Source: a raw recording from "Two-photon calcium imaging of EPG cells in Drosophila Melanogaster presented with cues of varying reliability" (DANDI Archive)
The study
The authors image EPG (head-direction, or compass) neurons in head-fixed Drosophila walking on an air-supported ball, with a visual stripe and/or wind as direction cues, to ask how cue reliability shapes the head-direction signal and how cues are combined and learned.

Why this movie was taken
One of many recordings, not chosen for what it shows. Adult female, fly 48, 60D05/GCaMP7f; brighter means more calcium, a proxy for activity. The protocerebral bridge runs across the frame; each half maps the full circle of directions. Top: fluorescence, mean of 12 planes, so depth is lost. Bottom: same view, rise above each pixel's 20th percentile, smoothed; leftover brain movement also shows. Motion-corrected in-plane; fixed contrast; possibly rotated or mirrored. 183 frames, 0 to 59.48 s, about 0.33 s apart (3 volumes averaged); scale not recorded. Closed loop, so the cue moves with the fly's turns: wind alone until 19.8 s (end of a 588 s block), then bright stripe alone. Cumulative heading: 0° at 0 s, 65° at 7.5-12 s, -32° at 19.5 s, 217° at 28.5 s, 221-253° at 33-42 s, 398° at 46.5 s, 551° at 58.5 s.

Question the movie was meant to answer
How is EPG activity distributed along the bridge over time, and does it change with the fly's turning or with the cue switch?

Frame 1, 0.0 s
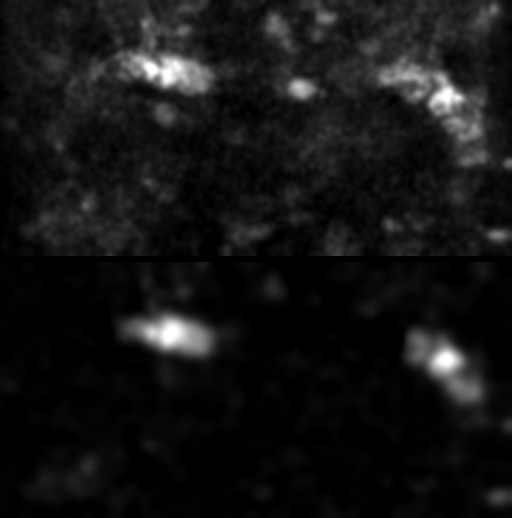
The compass system is holding one heading estimate, written twice: in each half of the protocerebral bridge, EPG neurons are active in one group of neighbouring glomeruli and quiet elsewhere. Each EPG neuron takes input in a wedge of the ellipsoid body and sends its axon to one bridge glomerulus, so the single bump known from the ellipsoid body appears here as a pair. In other work, local excitation and broad inhibition, partly through Delta7 neurons in the bridge, keep one bump alive, PEN neurons shift it as the fly turns (PMC5440168), and ring neurons carrying visual and wind signals anchor it to the world (PMC9477501).

GCaMP7f shows a bump spanning several glomeruli in one half, and in the other a strong peak flanked by weaker neighbours, as expected if activity falls off around the encoded heading. The compact spot near the midline, at the inner end of one half, is bright in raw fluorescence but absent from the activity map. Its signal is near its own baseline, so that part of the bridge is not in the bump now, whether the spot is EPG tissue or something lying over it.

The fly now has wind alone, after nearly ten minutes of it. Its coming turns test whether both bumps move together; the switch to a stripe at 19.8 s tests whether the compass jumps, weakens or carries on.

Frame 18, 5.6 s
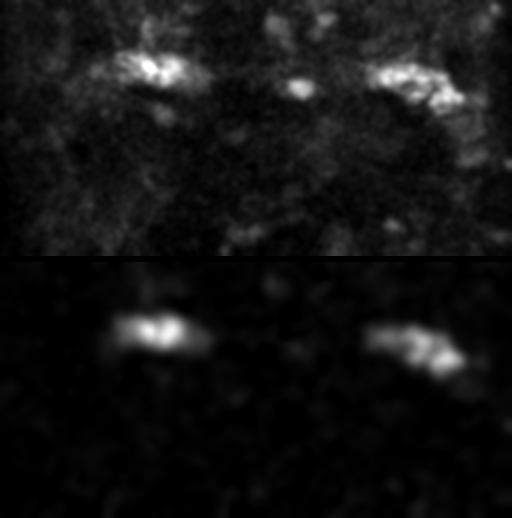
The compass holds its estimate nearly still for the first 4.6 s, then updates it within about a second, with both copies of the bump moving the same way along the bridge. In one half, the EPG axons in lateral glomeruli go quiet while medial ones are recruited; in the other, activity drains from the medial edge and strengthens laterally. That is what a shared rotation should look like here, because both halves map heading in the same order along the bridge. The spot between the halves stays put, so this is a change in which neurons are active, not brain movement.

The fly's heading goes from 0° to 65° by 7.5 s, so the shift probably tracks the start of that turn. PEN neurons are probably pushing activity to neighbouring EPG neurons, with wind input helping, though these frames cannot separate the two. The bump in the half that shifted medially is now longer, with a less dominant peak, perhaps because lingering GCaMP7f signal overlaps newly active glomeruli.

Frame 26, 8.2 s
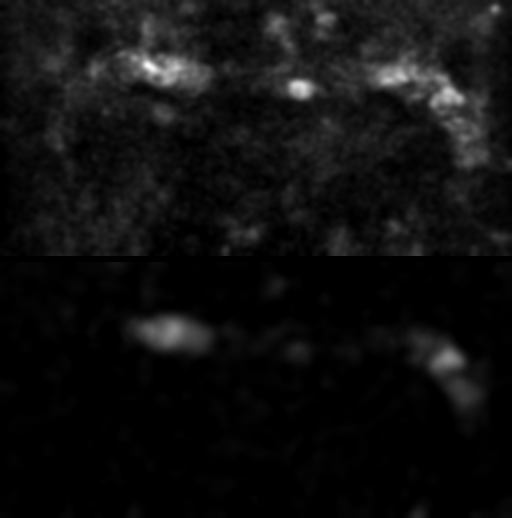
The compass takes back its update while the fly keeps its new heading, then dims. Within about 0.6 s both bumps have reversed: in one half the newly recruited medial EPG axons fade and lateral neighbours rejoin the peak; in the other, the lateral edge dims and activity returns medially. Apart from a one-frame repeat of the earlier shift at 7.5 s, both copies then sit close to where they began at 0 s, although heading is 51° at 6.0 s and holds at 65° from 7.5 s. The turn therefore moved the estimate only briefly. PEN drive may have pushed the bump before wind-derived input or the ring's own dynamics pulled it back; none of these inputs is imaged.

Both bumps also dim to about half of their earlier strength by 8.2 s, starting before the turn ends. In other work, EPG bump intensity in the bridge rises with turning speed (PMC5440168), so reduced turning drive is a likely cause; a weaker wind-derived signal cannot be excluded. The medial glomeruli remain bright in raw fluorescence because their baseline is high, not because the bump still sits there.

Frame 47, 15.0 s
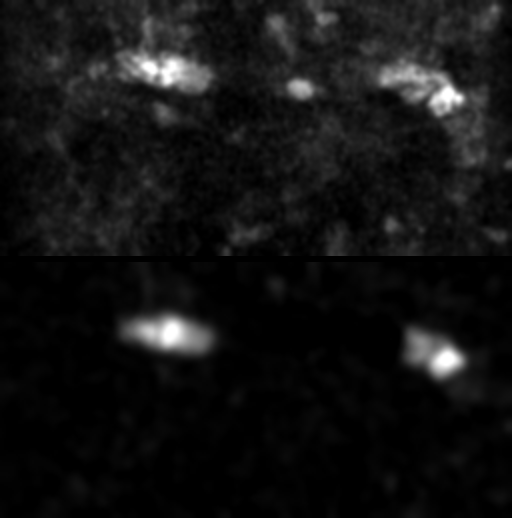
The compass nearly falls silent, then recovers its estimate close to where it left it. While heading holds at 65°, EPG activity fades in both halves, leaving about a sixth of the starting signal by 12.1 s. The compact spot stays bright, which argues against a loss of focus, and the faint trace that remains keeps the same spatial pattern.

By 12.7 s both bumps are returning, and by 13.7 s they are strong, with peaks in almost the same glomeruli. The revival coincides with the end of the still period, as heading falls from 65° at 12.0 s to 38° at 13.5 s, so renewed movement probably restores excitation to the ring. Weak residual EPG activity may have preserved the estimate, or steady wind input may have re-established it; these frames cannot separate the two.

By 15.0 s, one half has lost part of its lateral tail and gained activity medially, while the other extends slightly laterally. This small shared shift, of roughly a quarter of a glomerulus, is in the same direction as the update at 5.6 s, yet the fly is now turning the opposite way, reaching -11°. Under wind the compass is therefore not following this turn back.

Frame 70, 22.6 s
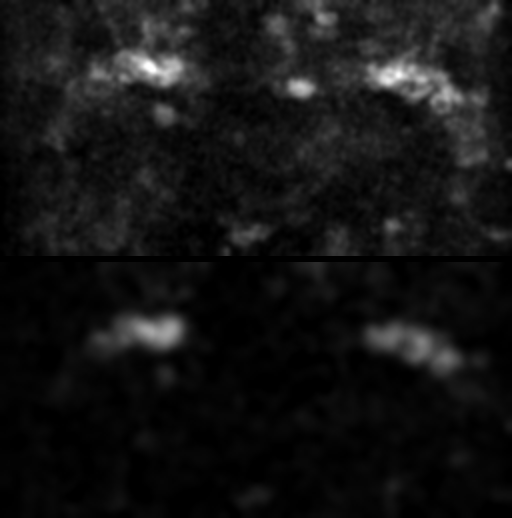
The compass carries its estimate through the cue switch without an immediate jump, then moves. Both bumps hold nearly still until 17.6 s, although heading has swung from 65° to about -31°, so the ring has hardly followed that 97° turn. At 19.0 s both copies briefly slip back by about half a glomerulus: lateral EPG axons join in one half while the other loses its lateral edge. Heading is -31° at 18.0 s and -32° at 19.5 s, so no net turn explains this, and it has reversed by 19.9 s, too soon after the switch to be a likely response to the stripe.

At 20.3 s one copy loses about a third of its strength while its partner hardly weakens, and the peaks stay put through 21.2 s. Stripe onset could cause this dimming, but a single switch cannot show it. Local EPG excitation and self-motion input can probably bridge the cue change.

By 22.6 s both bumps have shifted together by about one glomerulus in the direction of the 5.6 s update, as heading rises from -32° to 47°, so PEN neurons are probably relaying this turn. Both peaks are dimmer and flatter, which activity passing between glomeruli or weaker anchoring by the new stripe could explain.

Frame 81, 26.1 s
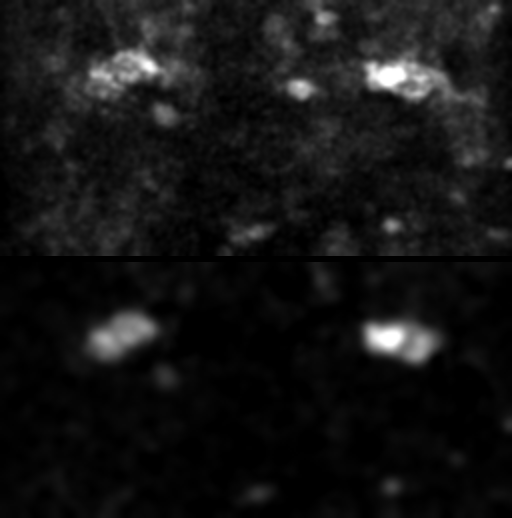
The compass does not move steadily but swings back and forth with the fly, both copies moving together. By 23.2 s, activity shifts slightly medially in one half and laterally in the other. By 24.2 s both bumps have swung the opposite way by more than a glomerulus, close to their position at 0 s: one now peaks sharply in a lateral glomerulus while its medial neighbours go quiet, and its partner gathers medially. By 24.8 s they have largely returned, and by 26.1 s they have moved past their 22.6 s positions, with the medial peak in one half matched by lateral activity in the other.

Heading falls from 47° at 22.5 s to 5° at 24.0 s and climbs to 98° at 25.5 s, so the excursion follows a real counter-turn, probably relayed by PEN neurons. A pull from the new stripe is not needed to explain it. The passing of one broad profile through a sharp one and back also shows that bump shape changes with place on the map.

One copy is now about twice as bright as at 22.6 s and the other about as bright as it was then, so the dimming in that first copy was transient.

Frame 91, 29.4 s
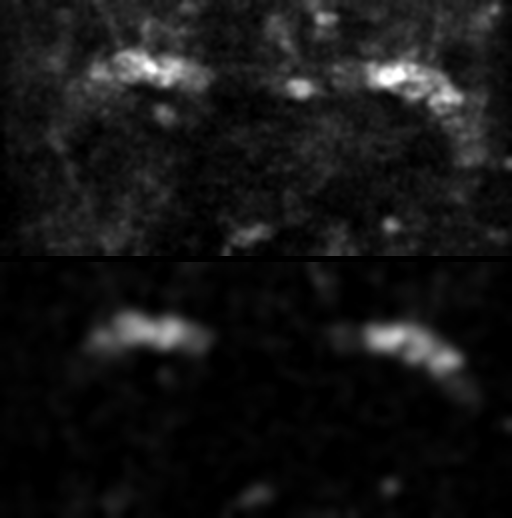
The compass falls well behind the fly, broadens, then swings back within about 0.6 s. By 26.8 s, EPG activity peaks in a more lateral glomerulus in one half and recruits a medial neighbour in the other, continuing the movement seen by 26.1 s. From 27.8 to 28.8 s both bumps then hold position but stay wide, with weak flanks added to the main peaks. Heading meanwhile rises from 98° at 25.5 s to 217° at 28.5 s, while the bump advances by less than half a glomerulus, so self-motion drive through PEN neurons is not moving it fully and the new stripe has not corrected it.

By 29.4 s the first half has lost most of its lateral activity and gained medially, while its partner dims medially and strengthens laterally, a shift of nearly one glomerulus. The compact spot does not move. Heading drops to 180° by 30.0 s, so a brief counter-turn of similar size probably explains this swing, although visual ring neurons pulling the bump toward a stripe-based estimate could contribute.

Lingering GCaMP7f may widen the trailing sides, but not the flank recruited ahead of the swing; competing self-motion and visual inputs could.

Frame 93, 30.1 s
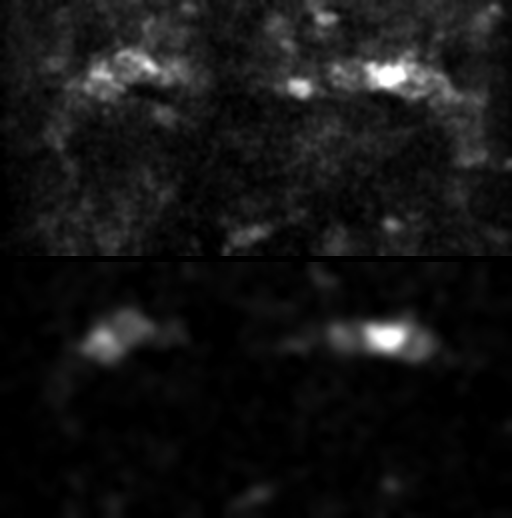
The compass reverses its latest swing within about 0.7 s and narrows again, with both copies moving together. By 29.7 s one half recruits its lateral glomerulus while the medial end weakens; by 30.1 s the lateral glomerulus leads and the medial ones are nearly quiet. In the other half, the lateral EPG axons fall silent as activity concentrates in a medial peak and its inner neighbour strengthens. Activity therefore passes between adjacent glomeruli rather than jumping.

The bumps end slightly beyond where they were before the swing, although heading has fallen from 217° at 28.5 s to 180° at 30.0 s. The recorded heading therefore supports a counter-turn for the swing but not an equal turn back for the return. A quick turn between samples, relayed by PEN neurons, could have driven it; so could a pull from the stripe or the ring settling forward. The quick return makes lasting re-anchoring at the 29.4 s position less likely. The rapid medial fading also suggests that lingering GCaMP7f contributed little to the second-long broadening before the swing.

One peak is now about twice as bright as its partner, perhaps from unequal GCaMP7f expression or local drive rather than a different heading estimate.

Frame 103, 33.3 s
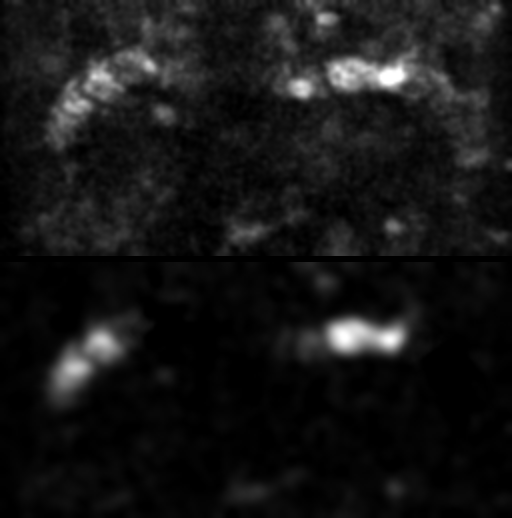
The compass first dims and recovers almost in place, then moves about one glomerulus in both copies within roughly 0.6 s. EPG activity weakens to a low at 31.4 s and returns by 32.4 s with its main peaks little moved, so its strength can change without its heading estimate. Heading changes only from 180° to 171° between 30.0 and 31.5 s, so a lull in movement drive could explain this, though walking speed is not given.

At 32.7 s both bumps widen, with weak flanks at either end in one half and lateral glomeruli recruited in the other. By 33.3 s the first has lost its lateral side and more than doubled its signal medially, while its partner has gone quiet medially and now peaks laterally. The shift continues in the direction taken by 30.1 s, and the early flank suggests a handover between neighbours rather than a jump.

Heading climbs from 171° at 31.5 s to 253° at 33.0 s, so PEN neurons are probably relaying this turn. The bump covers only about half of it, and a stripe-driven correction may also contribute.

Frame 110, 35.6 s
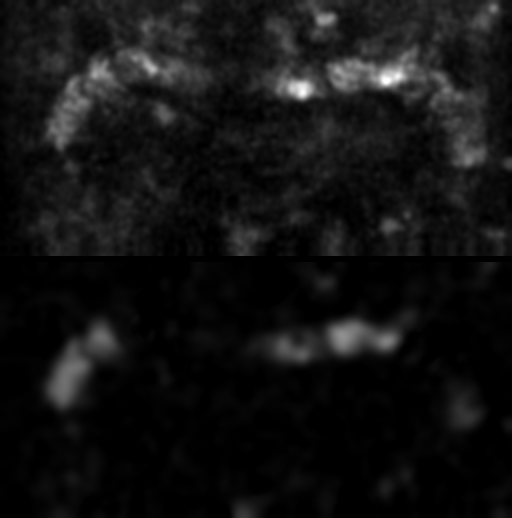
The compass weakens and broadens, and its centre drifts forward while the main peaks stay put. After 33.3 s both copies dim, first over about 1.3 s, then again between 35.3 and 35.6 s. EPG activity leans further into lateral glomeruli in one half and spreads to medial ones in the other, the shared direction of the previous shift, moving the centre of each bump by nearly one glomerulus without a full handover. As in the near-silence before 11.8 s, reduced movement drive is a likely cause of the dimming. Less excitation could also weaken the inhibition that keeps the bump narrow.

The drift is not explained by net turning, since heading slips from 253° at 33.0 s to 234° at 36.0 s. The bump had lagged the fly, so slow correction toward a stripe-based estimate is a possible cause.

At 35.6 s a weak patch appears at the far lateral end of the half spreading medially. That half's two ends represent neighbouring directions, so the bump may be wrapping around the ring; the brain moves too little in this frame to create it easily. The medial flank also reaches the compact spot, whose signal now rises with its neighbours, so the spot probably contains or overlies an inner EPG glomerulus.

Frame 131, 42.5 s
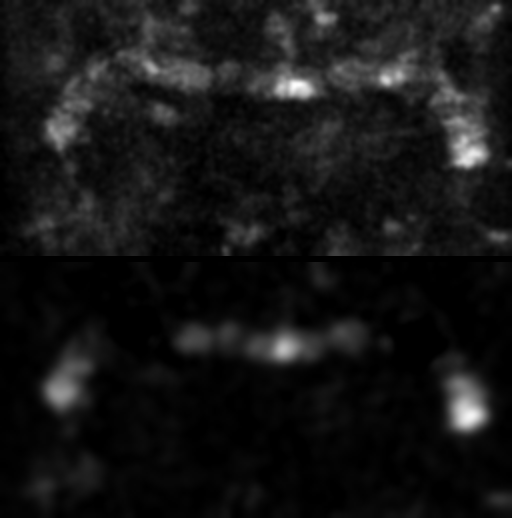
The compass carries its estimate around the end of its map. EPG activity first strengthens almost in place through 37.9 s, with a brief dip near 37.3 s. It then moves by handover: from 39.2 s, in the half that had been spreading medially, the old peak fades while the medial edge and the far lateral end both brighten. After a brief dip at 41.2 s, that lateral end is the strongest site by 42.5 s, and the other half, still active laterally, recruits its innermost glomeruli. Each half is now active at both ends, which represent neighbouring directions, so this is one bump per copy wrapping around rather than two competing estimates.

The handover at 39-40.5 s moves the bump by roughly three-quarters of a glomerulus while heading falls from 244° at 37.5 s to 221° at 40.5 s. Turning in the recorded direction cannot explain it; the lagging compass catching up with a stripe-based estimate is a plausible cause, but not shown. The stronger change at 42.5 s follows heading rising again, to 237° at 42.0 s, so it probably marks the start of the turn toward 398°, with PEN neurons likely supplying the push.

The lateral patch persists, which makes brain movement unlikely as its cause at 35.6 s, and the compact spot brightens with the bump.

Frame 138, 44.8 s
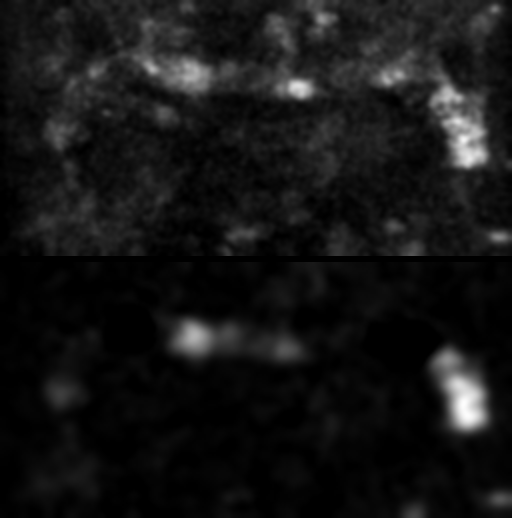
The compass completes its passage around the end of the map, in two advances separated by a partial retreat. By 43.1 s, in the half that wrapped onto its lateral end, EPG activity strengthens there, spreads toward the neighbouring medial glomerulus and fades at the old medial edge. Its partner loses lateral activity while medial glomeruli strengthen. Both copies slip back slightly by 44.1 s, then advance further between 44.4 and 44.8 s: the first leaves its old medial edge and fills several lateral glomeruli, while the second is nearly quiet laterally and peaks just outside its innermost glomeruli.

Each bump has re-entered its half from the opposite end and continued the same way, strengthening the reading of one wrapped estimate. The turn toward 398° at 46.5 s, relayed by PEN neurons, is the likely driver, and its pace may be uneven; pull from the stripe could also contribute. The compact spot dims as the bump passes, supporting its revised identity as high-baseline EPG tissue.

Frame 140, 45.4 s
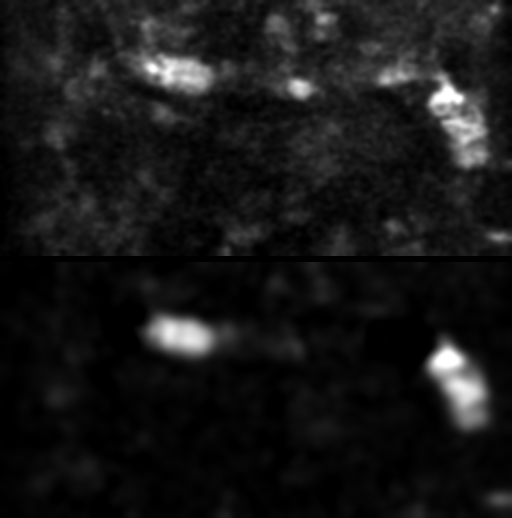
The compass leaves the end of its map behind, and both copies of the bump advance together and sharpen over 0.6 s. In the half that re-entered from its lateral end, EPG activity hands over medially: the innermost of the active glomeruli brightens at 45.1 s and leads by 45.4 s, while the lateral end dims. In its partner, the faint medial activity, including the compact spot, fades as the next lateral glomerulus joins the peak, and the weak leftover at that half's far lateral end also disappears. Neither half is now clearly active at both ends, as expected once a single wrapped bump has passed the seam.

The advance continues the direction of the last note without retreat, so the ongoing turn toward 398° at 46.5 s probably drives it through PEN neurons. The partner's peak also gains strength, not just position; faster turning or walking could add excitation, though speed is not given. The lateral end still active in the first half may be bump width or lingering GCaMP7f.

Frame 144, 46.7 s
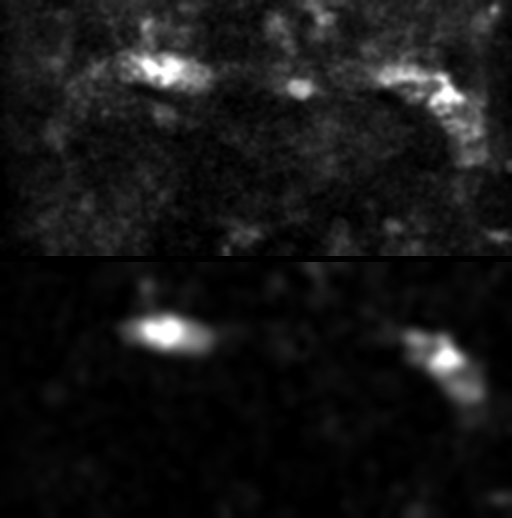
The compass keeps advancing the same way, but unevenly: for about a second the trailing side of each bump fades around a nearly fixed peak, then the leading side is recruited. In the half that re-entered from its lateral end, the EPG axons at that end dim steadily while the leading glomerulus stays strong. Its medial neighbour shows only a trace at 46.1-46.4 s, then clearly joins by 46.7 s. In the partner, the medial glomeruli weaken as the peak leans laterally, and at 46.7 s activity spreads into the next lateral glomerulus.

The two copies take this step together, with overlap between neighbours rather than a jump, so PEN neurons carrying the turn signal are probably still pushing the bump. Heading climbs from 345° at 45.0 s to 398° at 46.5 s, more than the bump has moved by then, so the late recruitment is probably the compass and GCaMP7f catching up with that turn. The lateral remnant noted at 45.4 s is now nearly gone, which fits a trailing edge, though indicator decay may have slowed its fading.

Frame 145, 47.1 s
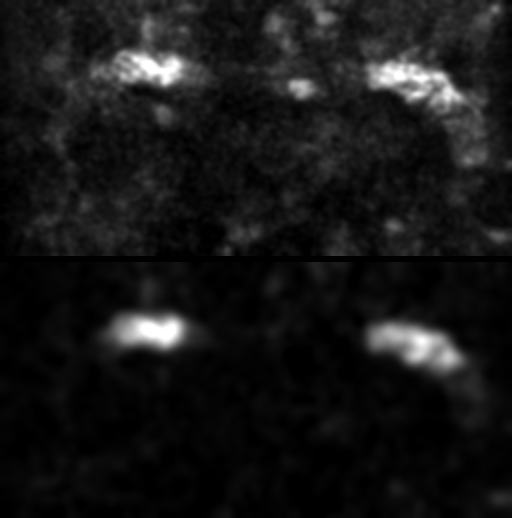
The compass takes a faster step in the direction it was already moving, shifting both copies by about one glomerulus within a single 0.33 s frame. In the half that re-entered from its lateral end, the trailing lateral EPG axons drop to a faint trace, the former peak weakens, and the medial neighbour recruited at 46.7 s strengthens as activity reaches one further medially. In the partner, the medial flank goes quiet while lateral glomeruli brighten beside the old peak.

Heading is 398° at 46.5 s and 394° at 48.0 s, so this step comes with no recorded net turn. The bump had been trailing the fly, so it is probably catching up, through delayed self-motion drive or a pull from the stripe; a short turn between samples is also possible. The first half now has a broad, flatter bump across several glomeruli, probably a handover in progress, though averaging three volumes would also smear a fast-moving bump. The abrupt trailing fade suggests the slower fading before 46.7 s was not set by GCaMP7f decay alone.

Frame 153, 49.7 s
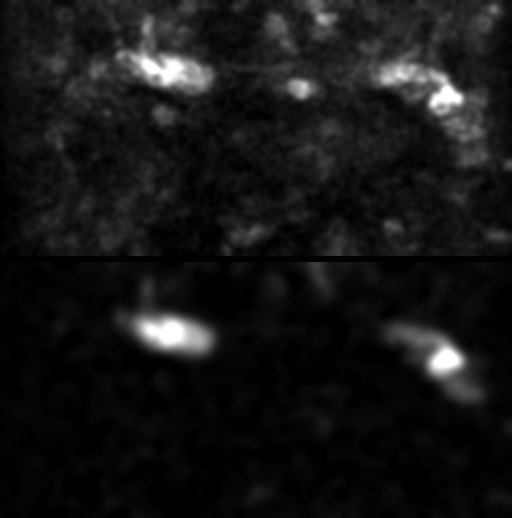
The compass stops advancing, holds for about a second, then swings back by about one glomerulus in both copies. At 47.4 s, the half that re-entered from its lateral end briefly loses lateral activity while its partner gains a weak lateral flank, but this slight advance has reversed by 48.0 s. Both bumps then stay nearly fixed through 48.7 s, as heading sits near 394°. By 49.3 s the first half's lateral glomerulus flares as its medial ones fade, and its partner recruits medially. By 49.7 s the first peaks sharply, with weak activity further laterally, while the partner loses its lateral side.

Heading falls from 394° at 48.0 s to 372° at 49.5 s, so PEN neurons are probably relaying a real counter-turn. The bump swings somewhat further than the sampled heading, so a faster turn between samples or a pull from the stripe may add to it.

The broad bump at 47.1 s persisted while stationary, so a handover or motion smear does not explain it well; an estimate lying between glomeruli, or weaker inhibition, fits better.

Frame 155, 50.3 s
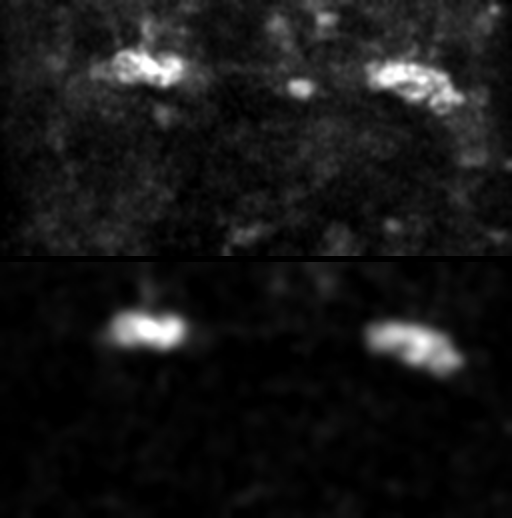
The compass reverses its counter-swing within about 0.6 s and resumes its earlier advance, with both copies moving together. In the half that re-entered from its lateral end, by 50.0 s the outermost EPG axons have dimmed and medial neighbours are strengthening while the sharp lateral peak still leads. By 50.3 s that peak has dropped and several medial glomeruli share the activity. In its partner, the medial side fades stepwise as more lateral glomeruli fill in. The leading side is recruited before the old peak gives way, so this is again a handover between neighbours.

PEN neurons relaying resumed turning toward 551° probably drive it, and the quick return argues against the 49.7 s swing being lasting re-anchoring to the stripe.

The flat, broad profile of 47.1 s returns in the same half at a similar place, while its partner is more compact. Local differences in GCaMP7f expression or glomerular layout therefore fit better than the weaker inhibition suggested earlier, which should widen both copies.

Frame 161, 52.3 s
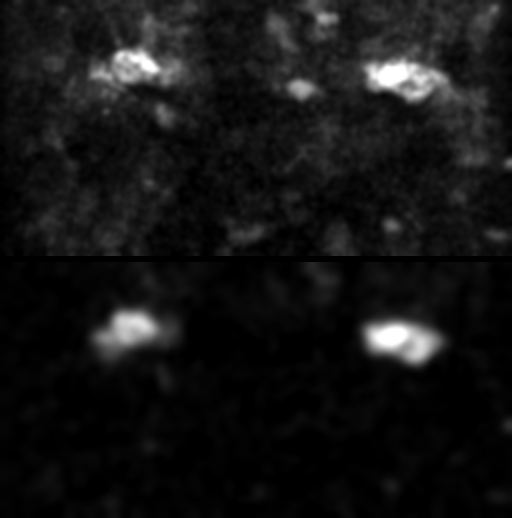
The compass keeps advancing in its resumed direction, quickly at first and then as a slow creep, without another reversal. By 50.7 s, in the half that re-entered from its lateral end, the trailing lateral EPG axons drop sharply and the lead passes to more medial glomeruli; its partner's medial lobe weakens as a faint lateral flank appears. Both copies then change little until about 51.3 s. By 52.3 s the first has gathered into a strong medial peak, while its partner's medial lobe is almost gone and the lateral flank has grown.

PEN neurons relaying a slow turn toward 551° probably drive this: the average turn of roughly 13° per second would move the bump by less than one glomerulus here. Trailing axons fade within a frame in one half but over more than a second in the other, so GCaMP7f decay alone does not set the pace.

The broad, flat profile has now left the first half while its partner looks flanked and dimmer, supporting local differences between glomeruli over a ring-wide change in inhibition.

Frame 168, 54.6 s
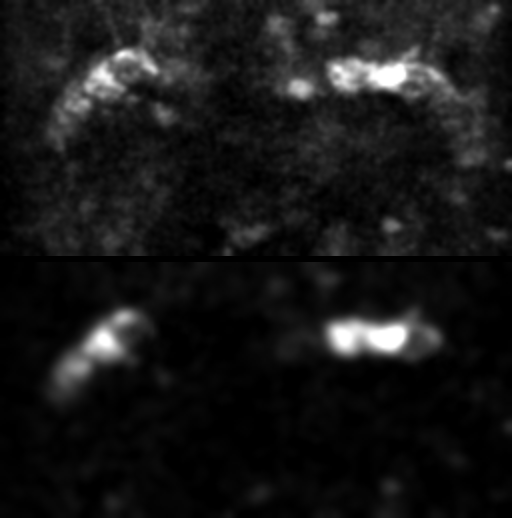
The compass pauses its advance for about a second while the fly makes its fastest recorded turn, then pushes on in the same direction, moving both copies by roughly one glomerulus. Through 53.6 s the peaks stay in place while the partner's faint medial lobe fades and its lateral flank firms up. At 53.9 s both leading sides switch on together: the half that re-entered from its lateral end recruits its next medial glomerulus, and its partner's lateral glomerulus takes the lead. By 54.6 s the first half's new glomerulus nearly matches the old peak, its lateral side has dimmed, and the partner's activity reaches further laterally as its former peak fades.

Heading jumps from 452° at 52.5 s to 568° at 54.0 s, about 77° per second, so PEN neurons are probably relaying a burst of turning. Yet both copies together advance only about 20° by 54.0 s and 50° by 54.6 s, at about 45° per glomerulus, so the compass again falls well behind a large fast turn. Recruitment again precedes the trailing loss. Both bumps are now wider, which fits a handover in progress, with GCaMP7f decay prolonging the trailing side.

